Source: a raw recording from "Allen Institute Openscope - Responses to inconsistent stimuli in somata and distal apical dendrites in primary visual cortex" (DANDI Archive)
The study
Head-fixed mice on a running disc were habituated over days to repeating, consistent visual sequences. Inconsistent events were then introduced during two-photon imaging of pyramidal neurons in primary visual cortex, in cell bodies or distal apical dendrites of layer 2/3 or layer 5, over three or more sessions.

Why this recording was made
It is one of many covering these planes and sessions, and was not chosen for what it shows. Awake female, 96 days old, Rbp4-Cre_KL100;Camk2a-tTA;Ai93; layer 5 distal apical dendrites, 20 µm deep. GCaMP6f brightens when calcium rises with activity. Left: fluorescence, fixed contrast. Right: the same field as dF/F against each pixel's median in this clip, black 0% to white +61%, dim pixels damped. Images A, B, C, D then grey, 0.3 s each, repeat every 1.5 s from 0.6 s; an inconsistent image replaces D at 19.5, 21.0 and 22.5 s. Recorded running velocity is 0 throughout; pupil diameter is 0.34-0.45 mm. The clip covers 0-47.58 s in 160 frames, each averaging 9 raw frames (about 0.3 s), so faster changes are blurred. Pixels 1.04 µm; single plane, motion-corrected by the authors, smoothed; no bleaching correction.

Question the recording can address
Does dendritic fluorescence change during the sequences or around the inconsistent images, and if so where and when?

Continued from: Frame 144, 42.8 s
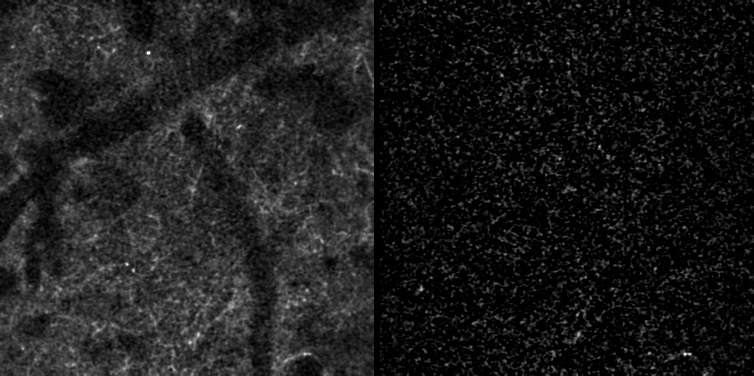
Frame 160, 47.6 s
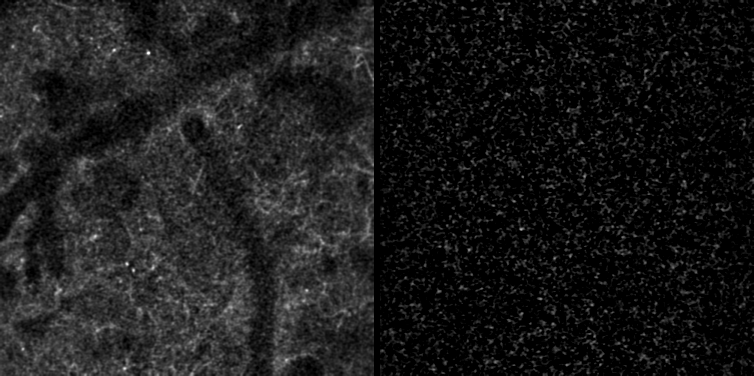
Two further groups of processes fire before layer 1 settles to rest. At 45.2 s, around the end of expected D, one short segment beyond the descending vessel brightens strongly with a fainter tail toward the vessel, and a beaded, broken process below it rises over roughly 100 µm. One tuft sharing a dendritic spike or back-propagating burst is plausible, but the pieces do not visibly join, and the beading could also mean an axon. All are back in the noise by 46.1 s.

At 47.0 s, around grey-to-A, a stronger event lights a curved segment near the upper far corner, a stretch at the far edge and several sites along the upper margin, one of them the process that flashed at 18.3 s. A piece of the hooked dendrite at the lower edge brightens with them. These sites could belong to one wide tuft or to several cells active together. The signal halves by 47.3 s and is gone by 47.6 s.

Across the clip, tufts fire sparsely and at varied phases, and three inconsistent images produced no repeatable response, though so few trials cannot exclude a weak one. Under these events the whole field shows a faint rhythm locked to the 1.5 s sequence, about 2% from its low around B and C to its high from D into grey. Averaged neuropil therefore probably does follow the images, even though single branches do not.

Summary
Layer 5 pyramidal neurons send apical tufts into layer 1, where, in other work, they receive feedback and long-range input. GCaMP6f reports calcium entering these branches through dendritic spikes, back-propagating bursts or local synaptic input, which this recording cannot separate. The tufts were mostly quiet, as at 0.0 and 47.6 s, with sparse events that returned to rest within about a second. Three largely different branch sets fired strongly along the lower edge: one at about 6.0, 20.0 and 23.6 s, a second at 12.6 s and a third at 42.2 s. Probably each belongs to a different neuron, or a few, with interleaved tufts. Other groups fired around the descending vessel (12.9-13.2 s), below the left vessel (13.8 s), beside the large vessel (20.6 s), between the vessels (28.7 and 33.2 s), beyond the descending vessel (45.2 s) and near the upper far corner (47.0 s). Sets of distant puncta rose together in slower episodes. The whole field also brightened by 5-7% for moments, at about 10.8, 13.5, 18-20 and 34.4 s, mostly while the pupil was wider. Vessel profiles stayed constant, so focus shifts explain little of this.

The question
The movie answers this partly. Dendritic fluorescence changes during the sequences in two ways. Small branch groups fire sparsely without a fixed phase: the one set that fired three times did so around C (6.0 s), grey-to-A (20.0 s) and B-to-C (23.6 s). Beneath them, the whole field follows the 1.5 s sequence faintly, about 2% from a low around B and C to a high from D into grey. Part of the dip at C also appears in the vessels, so not all of it is dendritic calcium; the rest grows with tissue brightness, as a neuropil response would. The inconsistent images gave no repeatable change. After the first, one tuft fired (20.0 s), and the field stood 4-5% high, but expected Ds at 10.8, 13.5 and 34.4 s reached more. After the second and third (21.5 and 22.7 s) that tuft was silent and the field near baseline; 23.6 s came 0.8 s after the third ended. Events at 6.0, 12.6 and 42.2 s needed no inconsistent image. Three trials and 0.3 s averaging cannot exclude a weak, delayed or cell-specific mismatch response.

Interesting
1. Each lower-edge set lit up as a unit over roughly 190 to 320 µm within one frame, and one set repeated its layout three times. In V1 layer 5 neurons, sibling tuft branches almost always share their events [PMC6974354], so three sets suggest three tufts. I am confident that the sets differ, less so of the number of cells. Sparse labelling with volumetric tracing, plus simultaneous soma and tuft imaging, would test this and separate somatic bursts from dendritic spikes.

2. Field brightness tracked pupil diameter in 2 s averages (rank correlation about 0.6), with the mouse still. Stronger links appeared in three similar recordings. Arousal-linked neuropil activity is plausible, since neuropil in mouse V1 fluctuates coherently over at least 200 µm and depends on brain state [PMC5519560]; blood volume or slow drift could contribute. Confidence is moderate. An activity-independent structural marker imaged alongside GCaMP, with continuous pupil tracking, would test it.

3. Four puncta up to about 270 µm apart rose and fell together (correlations above 0.8) near 3.3, 6.0, 13-15 and 39-41 s, and a separate pair below the left vessel did the same at other times. Two axons with strings of boutons are my best guess; confidence is moderate for shared activity, low for axons. Tracing the process in a z-stack and staining for presynaptic markers would distinguish these.

